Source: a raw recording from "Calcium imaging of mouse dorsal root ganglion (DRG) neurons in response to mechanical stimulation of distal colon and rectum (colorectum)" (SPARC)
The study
The authors remove mouse colorectum, spinal nerves and DRGs together, keep them in warm Krebs solution (32–34°C), stimulate the colorectum mechanically (distension, mucosal shear) and then chemically, and image the attached ganglia.

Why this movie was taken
It is one of many recordings made to find which DRG neurons respond to colorectal stimuli. It shows the L1 ganglion of mouse 20201008 (saline group; sex and age not given). VGLUT2 sensory neurons express GCaMP6f, brighter when calcium rises; widefield. Only a small share of a ganglion's neurons serve the colon. The stimulus, read from the file name, is graded distension in steps from 15 to 60 mmHg; onset times are not recorded. "Lyr2" probably means a second focal layer (unsure). Left: fluorescence as deposited, reduced in size. Right: same field, aligned, each spot's rise over baseline relative to its surroundings (black none, white 7%), lightly smoothed; it hides field-wide changes, and focus shifts, movement, debris or dust can light it up. 175 frames, one kept in 7 of 1225, so brief events can be missed. No time stamps; complete recordings in the series last about 30–35 s. Scale unknown.

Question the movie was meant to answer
Do any neurons in this ganglion change calcium during colorectal distension, and if so which, when and where?

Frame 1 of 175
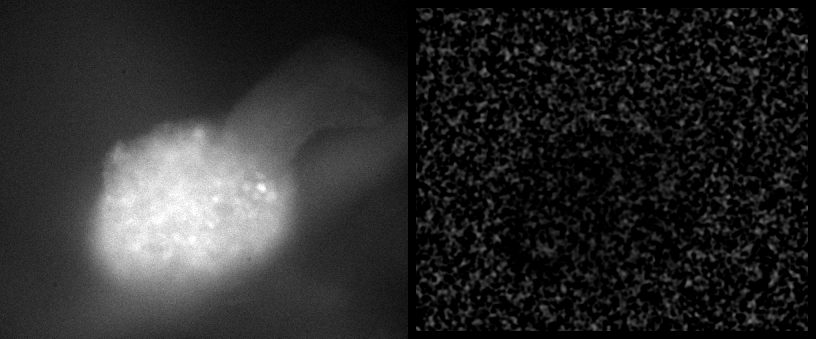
The L1 ganglion is packed with the cell bodies of sensory neurons, and most of them belong to VGLUT2 neurons carrying GCaMP6f, so the whole ganglion glows above the dim, cord-like tissue leaving one end, probably its nerve or root with labelled axons. Each neuron sends one branch to the periphery and one toward the spinal cord. From other work, the mouse distal colorectum is served by thoracolumbar ganglia including L1 as well as by lumbosacral ones (PMC6513768), and the thoracolumbar afferents travel mainly in the splanchnic nerves. Stretch of the gut wall opens mechanosensitive channels in their endings, and spikes travel up the axon and can invade the soma, where voltage-gated channels admit calcium. Graded distension therefore asks which few somata brighten, and at what pressure: low-threshold neurons should join at 15 mmHg, high-threshold ones from about 30 mmHg upward (PMC6513768).

At this moment no neuron shows a calcium rise. The rise-over-baseline map holds only fine speckle, weaker over the ganglion, where brighter signal makes noise proportionally smaller. A few somata near the nerve end already stand out in raw fluorescence, but this is standing brightness, not a response; they may express more GCaMP, sit in better focus, or hold high calcium because of dissection damage. Whether pressure has been applied yet is unknown.

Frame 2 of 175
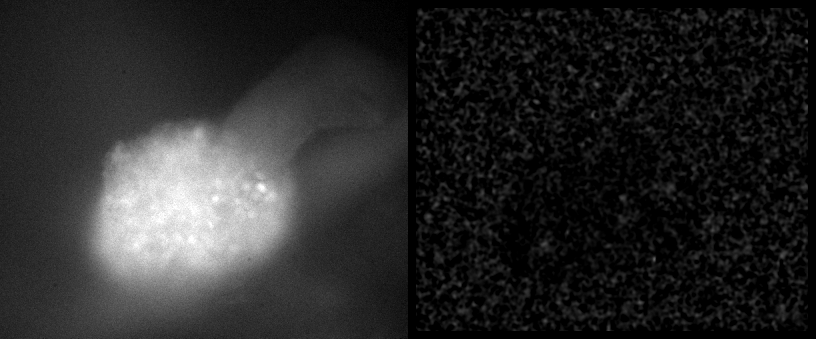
The ganglion stays quiet: no soma shows an abrupt calcium rise over this interval. Most of the faint speckle in the rise map has rearranged and dimmed slightly, so it is noise rather than firing. Two faint cell-sized patches can just be made out at frame 2, over the brightest soma near the nerve end and over a bright soma on the opposite, lower side, each only about 1% above baseline. One frame cannot tell whether they are firing or simply slightly brighter cells at the start of the record.

If this recording lasts about as long as others in the series, roughly 0.2 s separates these frames. In other neurons, GCaMP6f signals from a spike train usually take several hundred milliseconds or more to fade, so a vigorous burst between the two frames should have left some glow here. A single spike invading a soma could still be lost in the noise. Colorectal afferents with somata in this focal layer are therefore probably silent or firing very little, either because pressure is not yet on or because it is below their threshold.

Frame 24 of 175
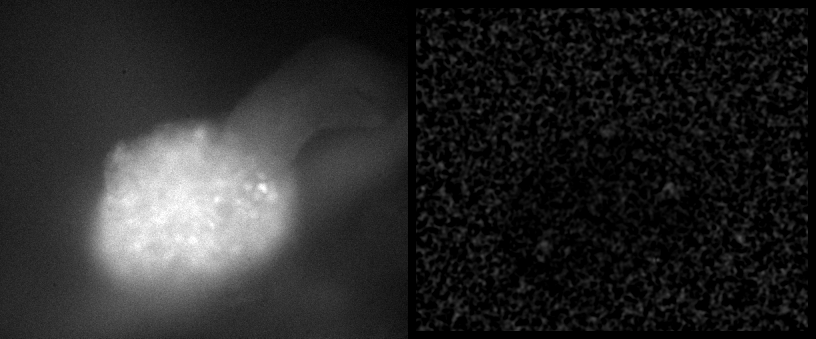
The ganglion is probably pulled for the first time in this stretch, but none of its neurons responds. From about frame 8 to 11, near 2 s if the recording has the usual length, the tissue creeps about a tenth of a soma's width toward its nerve end, measured against dust fixed in the optics, and is still held there at frame 24. A shift starts at the same point in two other distension recordings, one from another focal layer of this ganglion and one from another mouse, but no matching shift was found in two mucosal-shear recordings. The pull is therefore probably tied to the stimulus, most simply the filling gut tugging through its nerves, and the first pressure step is probably on.

No soma jumps at this onset or during the hold. Two faint patches, over the brightest soma near the nerve end and over a bright soma on the lower side, keep their place but were there before the pull began and do not build up with it. A burst of afferent spikes should make GCaMP6f jump and then decay, which neither cell shows.

If the step is the lowest one, low-threshold colorectal neurons in this layer are probably absent or firing too little to see.

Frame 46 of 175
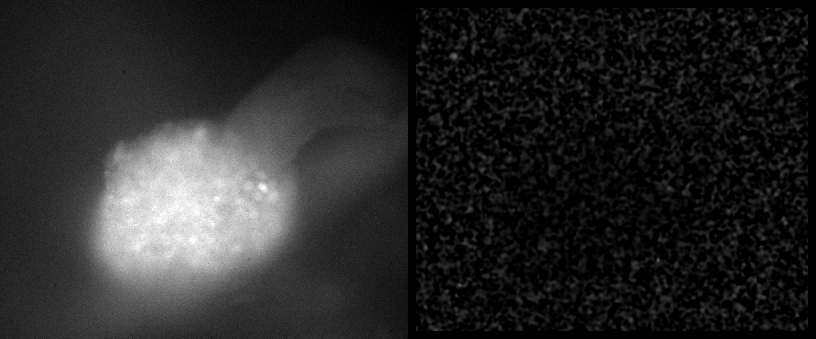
The ganglion relaxes and is then pulled a second time, and its neurons still do not respond. The tissue slips back between about frames 31 and 34, rests for roughly 1.5 s, and is drawn toward the nerve end again at frame 41, by about a tenth of a soma's width, where it stays at frame 46. The first hold lasted about 4.5 s, close to the 5 s steps used in the group's earlier distension protocol (PMC6513768), so this is probably the end of one pressure step and the start of the next. No soma jumps at the release or at the second onset.

The two faint patches over bright somata have dimmed toward the speckle. They fade slowly rather than in step with the pull, by only 1–2% relative to neighbouring tissue, while the whole ganglion also dims by nearly 2%. Photobleaching, or a slow fall from mildly raised resting calcium, explains that better than movement or firing. The small spot now lit far outside the ganglion lies where there are no somata, so it is not a neuronal response.

If pressure has now stepped up, it has not recruited a visible colon afferent here; such cells may be few or absent in this layer.

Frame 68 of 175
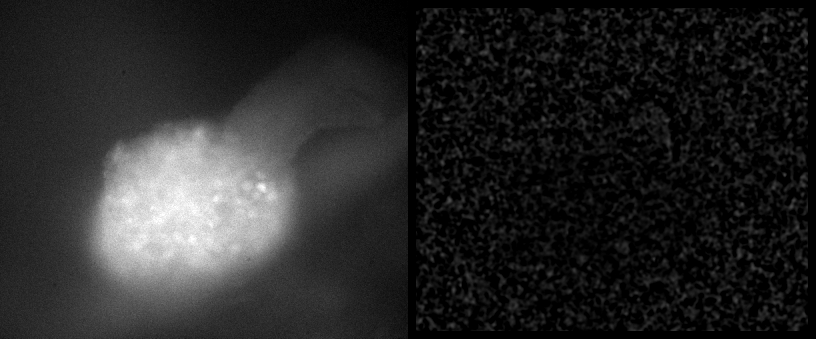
The second pull on the ganglion is held and then let go, again without recruiting a neuron. The tissue stays displaced toward the nerve end until frame 64 and springs back within about a frame, so this hold also lasted about 4.5–5 s. That matches the first one and fits a pressure step ending, though the pressure itself is not recorded. No soma in this layer makes a rise that lasts through the hold or begins with it.

Soon after the release, at frames 67–68, a faint patch with a streaked margin appears in the rise map where the nerve or root joins the ganglion. The raw fluorescence there also rises, by only about 1% relative to the ganglion, over an area broader than a soma. The tissue neither moves nor changes sharpness at that moment, having already returned to rest, so the flash is not explained by the release itself. Debris drifting past out of focus is possible. Firing axons are a weaker alternative, because few fibres here should serve the colon and the gut is probably no longer being stretched.

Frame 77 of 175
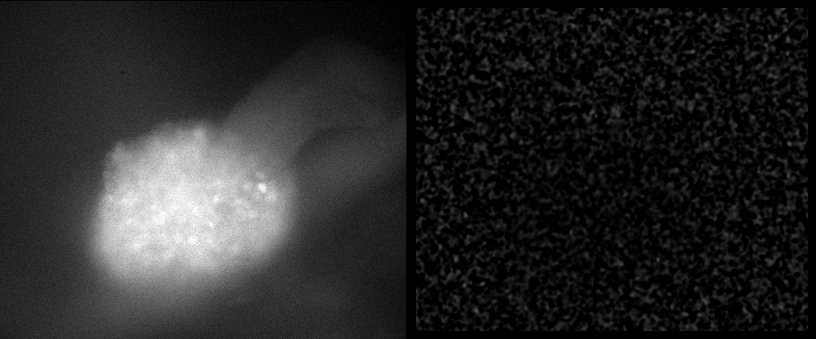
The ganglion is pulled toward its nerve end for a third time, and its neurons remain quiet. The shift begins at frame 73 and is complete by about 75: fixed specks jump sideways while the somata keep their place, because the recording was stabilised on the tissue. It comes about 32 frames after the second onset, as the second did after the first, and it is larger, about an eighth of a soma's width. Regular onsets with growing size are what a staircase of colorectal pressure, pulling through the nerves, would produce. If the steps run in the usual order, this is probably the third, near 45 mmHg, but that is inferred from motion alone. No neuron lights up with the shift.

The brief signal at the nerve junction has almost gone by frame 69, about 0.2 s later if the recording has the usual length, and leaves no trace by frame 71. GCaMP6f would usually fade more slowly after a burst, so axonal firing looks less likely still, although its cause stays open.

Colon afferents here are therefore above their reach, absent from this layer or firing too little to see.

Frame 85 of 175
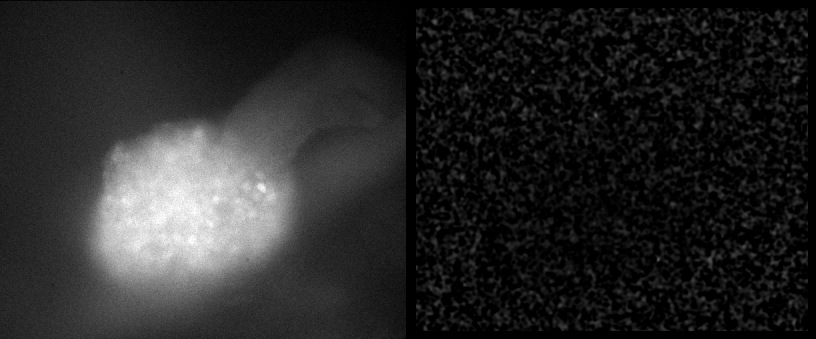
The ganglion stays pulled toward its nerve end as the recording nears its midpoint, and its neurons remain silent. No soma makes a calcium rise that lasts beyond the frame-to-frame flicker during this sustained third displacement, and the bright group near the nerve end keeps its standing brightness. Afferents driven by a held pressure should fire repeatedly and keep their somata bright, so even a small lasting rise would have been expected to show. The nerve junction also stays dark in the rise map, so the brief signal around frame 68 has not recurred now that the ganglion is being pulled, which argues further against distension-driven axons there.

One pinpoint on the ganglion's lower margin holds its place through most of this stretch, but it is smaller than a soma and sits beside a dark speck. It is dust whose position relative to the tissue has changed: a spot at the same place in the field follows the tissue shift in a recording of a different ganglion too.

If this is the third pressure step, it has not visibly recruited a neuron here; a response limited to higher pressures remains possible.

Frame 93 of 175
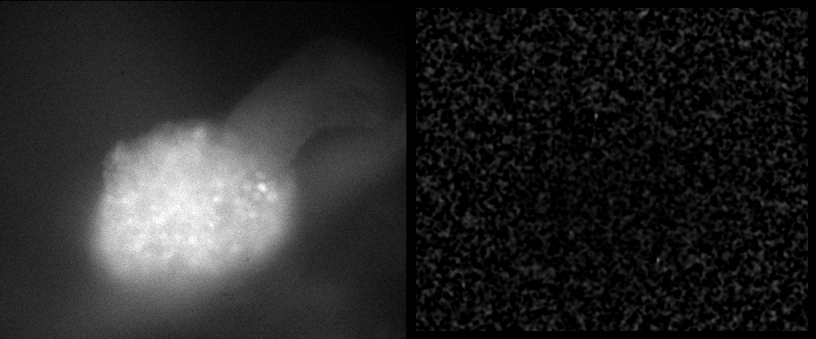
The neurons in this layer stay silent past the midpoint of the recording while the ganglion remains pulled: no soma brightens and then decays, and the bright group near the nerve end holds its standing fluorescence. The pull is sustained, and the tissue may creep slightly further toward the nerve end, as it does over the same frames in another mouse's distension recording. The pinpoint beside the lower margin is a little clearer at frames 92 and 93, along with a similar one at the upper margin and a third well outside the ganglion, next to another dark speck. All are smaller than a soma, and the outlying one cannot be a neuron. Their strengthening together fits tissue moving a little relative to fixed dust.

Slow yielding of a gut held at constant pressure could add such creep, but that is a guess. The displacement has now lasted about 4 s, much as the two before it did, so pressure is probably on. If so, colon afferents in this layer are sparse, absent or still below threshold.

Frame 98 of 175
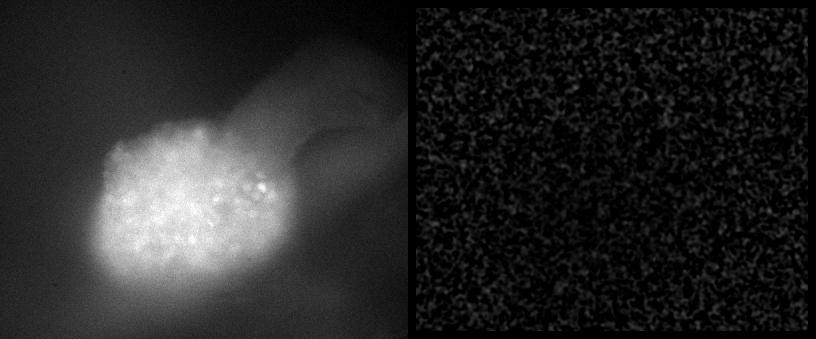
The neurons in this layer are still silent as the ganglion is released from its third pull. The pinpoints at the upper and lower margins persist through frame 96 and fade at 97–98, just as the fixed specks jump sideways, opposite to their shift around frame 74. Independent neurons would be unlikely to switch off in step with a shift of the tissue, so this strengthens the reading of the pinpoints as dust moving relative to the ganglion.

The ganglion stayed displaced for about 4.5–5 s, if the recording has the usual length, the same duration as the two smaller holds before it. Three equal holds at equal spacing are hard to explain by gut contractions or irregular bath flow, and fit a valve-timed pressure step pulling on the nerves and then easing. No soma brightens during the displacement or at its release, so this step too recruited no visible colon afferent here.

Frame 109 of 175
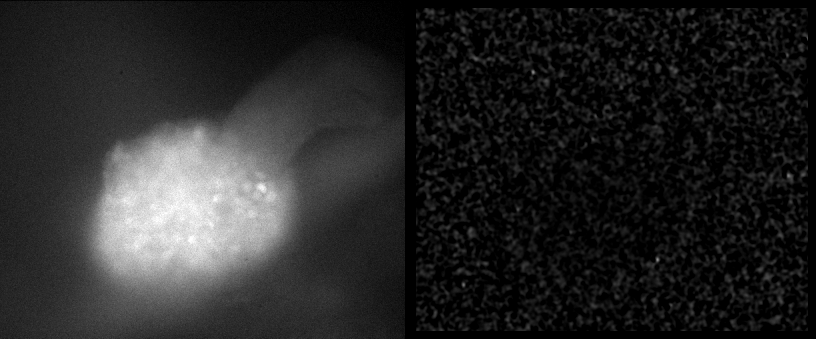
The ganglion is pulled toward its nerve end a fourth time, and further than before, yet its neurons stay silent. It rests through frame 105, then at 106–107 the fixed specks jump sideways relative to the tissue, by nearly a fifth of a soma's width compared with about an eighth in the third pull. The lower-margin pinpoint returns together with others outside the ganglion, some beside dark specks, and all are smaller than a soma, which again fits dust rather than calcium.

The onset comes about 33 frames after the third, keeping the spacing of the earlier ones. A fourth and largest displacement is what the last step of a 15, 30, 45 and 60 mmHg staircase should produce, so this is probably the 60 mmHg step, though pressure itself is not recorded. High-threshold neurons should join by now. The bright group near the nerve end shows no calcium rise, and in the first 0.6 s or so no other soma does either.

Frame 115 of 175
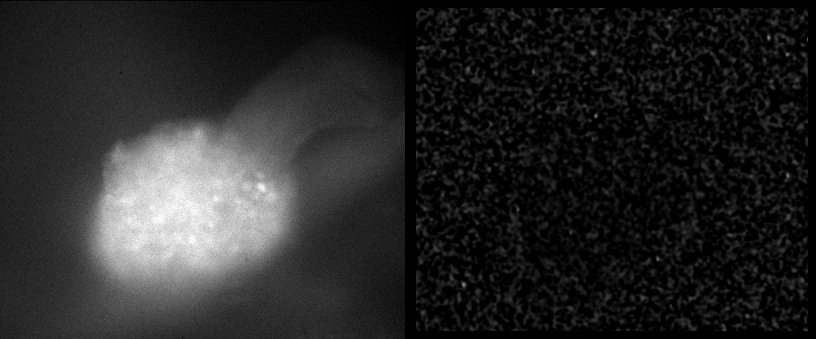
The neurons in this layer stay silent for about another second, if the recording has the usual length, while the ganglion remains held at its largest displacement. No soma brightens and decays, and the bright group near the nerve end keeps its standing fluorescence.

Only the pinpoints attributed to dust change. The one at the lower margin holds through frame 114 and is fainter at 115, while the one at the upper margin is lit from about frame 111, and others outside the ganglion come and go in strength. The tissue's position shows no matching change, so this is flicker in weak spots rather than further movement. A steady hold like this fits a sustained pull through the nerves under constant pressure.

If this is the 60 mmHg step, its first 2 s or so have recruited no visible colon afferent here. In another mouse's L1 recording one soma brightens by several percent after the same point, so the method can show such a response; a weak one could still be lost in the noise.

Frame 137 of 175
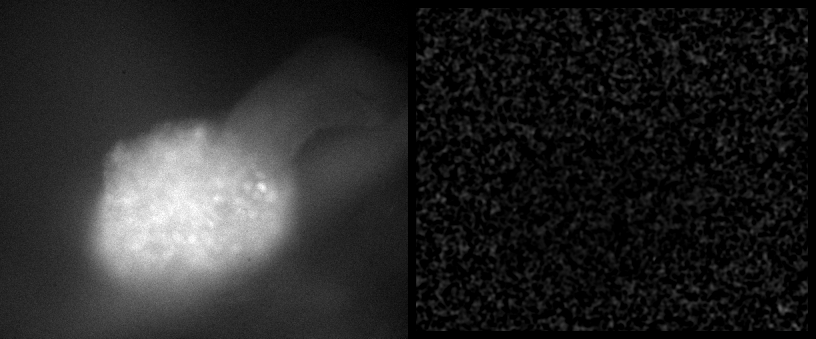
The neurons in this layer stay silent through the rest of the largest pull and its release, with no soma brightening while the tissue is displaced or after it returns. The lower-margin pinpoint is clear at frames 119 and 122, still present at 126 and fading at 130, as the fixed specks jump back the way they did around frame 97.

This displacement lasted about 24 frames, nearly 5 s if the recording has the usual length, like the three before it. Four holds of equal length, evenly spaced and none smaller than the one before, match the four-step distension protocol of earlier work, 15 to 60 mmHg at 5 s each (PMC6513768). The ganglion's own motion thus probably marks the pressure steps, with the gut pulling through its nerves; a disturbance of the bath by the same valves would be timed alike. In that case even the step near 60 mmHg recruited no visible colon afferent here. A lasting rise of about 1% should have shown over a whole hold, though weaker, brief or out-of-focus responses could be missed.

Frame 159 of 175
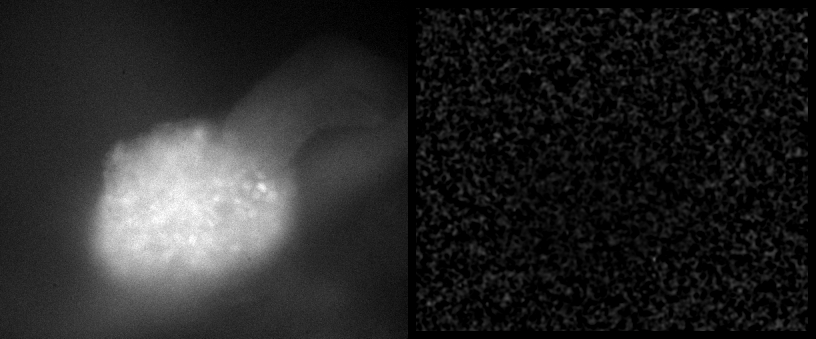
The neurons in this layer remain silent over roughly another 4 s, if the recording has the usual length, and the ganglion is no longer pulled. No soma makes a rise that lasts and decays, and the bright group near the nerve end keeps its standing fluorescence, so its calcium has probably not risen noticeably. No delayed or after-discharge response follows the fourth release.

A fifth displacement on the earlier spacing should have begun near frame 138, yet the tissue keeps its resting position throughout. The faint pinpoints that come and go around frames 152–159 are not accompanied by any shift of the tissue, so they are flicker in the noise. A run of four pulls that then stops fits a four-step pressure staircase and makes continuing gut contractions or a cycling bath less likely.

The gut is therefore probably back at its starting pressure, and any colon afferents in this layer have given no visible response.

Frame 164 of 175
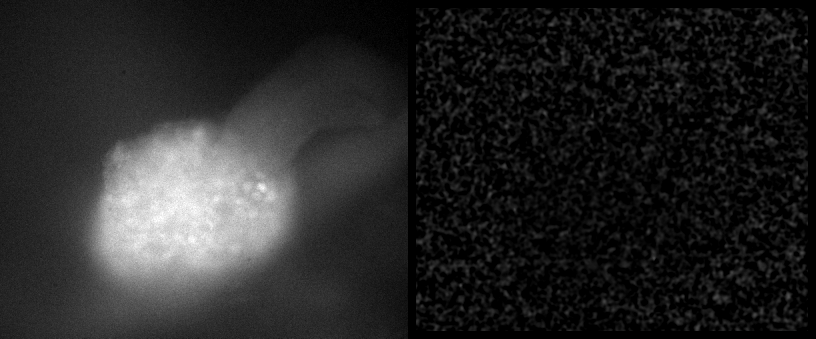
The neurons in this layer remain silent over roughly another second, if the recording has the usual length: no soma brightens and decays. The bright group near the nerve end softens for a moment around frames 161–162 and is crisper again by 164, without any matching rise in the map, so a brief focus change is more likely than calcium entry.

The ganglion stays in place. The fixed specks do not jump relative to the tissue, and the faint pinpoint outside it that lights at about the same moment lies where there are no somata. Nothing suggests a further pull on the nerves, so the gut is probably still unstretched and this stretch serves as a resting period after stimulation.

With only about 2 s left, a delayed response would have to begin almost immediately to be seen. Because the earlier pulls suggest that pressure did reach the gut, the silence now points more to absent, out-of-focus or weakly firing colon afferents than to a missing stimulus.

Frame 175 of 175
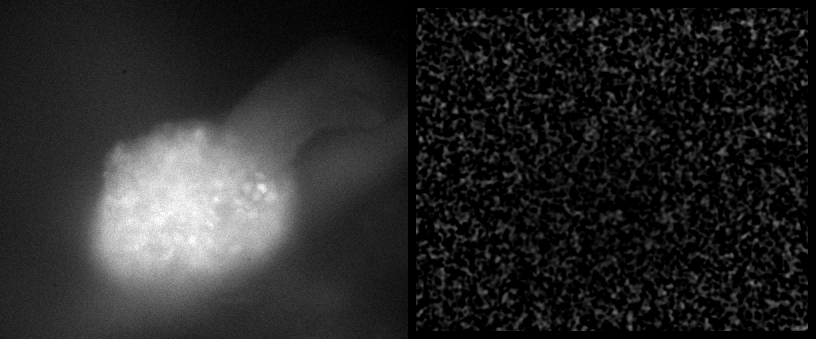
The neurons in this layer stay silent to the end: no soma brightens and decays in the last 2 s or so, if the recording has the usual length. The bright group near the nerve end keeps its standing fluorescence, and the ganglion does not shift again. The stronger speckle at frame 175 covers tissue-free areas too, so it is not a late response; it probably comes from less smoothing at the end of the record, which may also explain the dimming from frame 1 to 2.

For the movie's question, no neuron here shows a convincing calcium response to distension. The clearest events were four evenly timed pulls on the ganglion, the last clearly the largest, which probably mark the four pressure steps, and none recruited a soma. Colon afferents are probably absent or very sparse in this layer, or were not driven hard enough. The timing of pressure is inferred from motion, not recorded, and brief or weak responses could have been missed.

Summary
Colorectal afferents have their somata in the DRG. Gut stretch should open channels in their endings, and spikes reaching the soma admit calcium and brighten GCaMP6f. Times below assume about 35 s in total.

The L1 ganglion began with broad standing fluorescence and a few brighter somata near the nerve end. It was then pulled toward its nerve end four times, each for nearly 5 s: frames 8–31, 41–64, 73–96 and 106–129 (about 2–6, 8–13, 15–19 and 21–26 s). The first two pulls were about a tenth of a soma's width, the third about an eighth, the fourth nearly a fifth. The tissue returned to rest between pulls and was not pulled again. Equal length, even spacing and growing size match the group's published staircase of 15, 30, 45 and 60 mmHg for 5 s each (PMC6513768). The same schedule appears in another layer of this ganglion and in another mouse's distension recording, and was not found in two shear recordings. The pulls therefore probably mark the pressure steps. No soma brightened and decayed at any stage. The whole ganglion dimmed by about 3%, probably by bleaching, and two bright somata faded 1–2% more than their surroundings without any burst-like jump. A flash of about 1% at the nerve junction (frames 67–68), after the second release, lasted under half a second and stays unexplained.

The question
No neuron in this layer showed a convincing calcium response, so there is no responder to place or time. At none of the four probable pressure steps did any soma hold a rise of about 1% or more; the spots that did follow the steps sit at the same places in a different ganglion's recording and are dust. A rise of about 4% lasting 0.6 s should have been seen, as should a change of more than about 0.5% shared by the ganglion at a step. In another mouse's L1 recording, one soma rose about 6% during the fourth pull, so the method can show a response. Single spikes, shorter or out-of-focus responses, and rises in the partly saturated brightest somata could be missed. Colon afferents in this layer are thus probably absent, very few or weakly driven; an unstimulated gut is less likely, though pressure itself was not recorded.

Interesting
1. The ganglion's own motion probably reports the stimulus. Gut filling may pull through the nerves, or the valves may disturb the bath. Confidence is high for four displacements, moderate that they mark the pressure steps, low for the mechanical route. Test: log pressure with imaging, and repeat with the gut end of the nerve cut or slackened and with the valves run on an empty line. The earlier protocol already had nifedipine in the bath (PMC6513768), so if it was used here gut contraction is a weaker explanation.

2. Several somata near the nerve end stayed bright throughout (frames 1 to 175). They may express more GCaMP, hold high calcium after dissection damage, or simply be in better focus; different somata stand out in the other layer of this ganglion, which favours focus for some. Confidence is high that they are bright, low for why. Test: focal stacks, a ratiometric calcium dye, a viability dye, and high potassium to see whether they can still respond.

3. No soma showed clear spontaneous transients, suggesting that neither dissection nor repeated pulling on the ganglion provoked strong ectopic firing here. Unresponsive cells or low sensitivity could look the same. Confidence is moderate for absence of strong bursts, low for health. Test: a longer unstimulated recording, then nerve shock and high potassium.

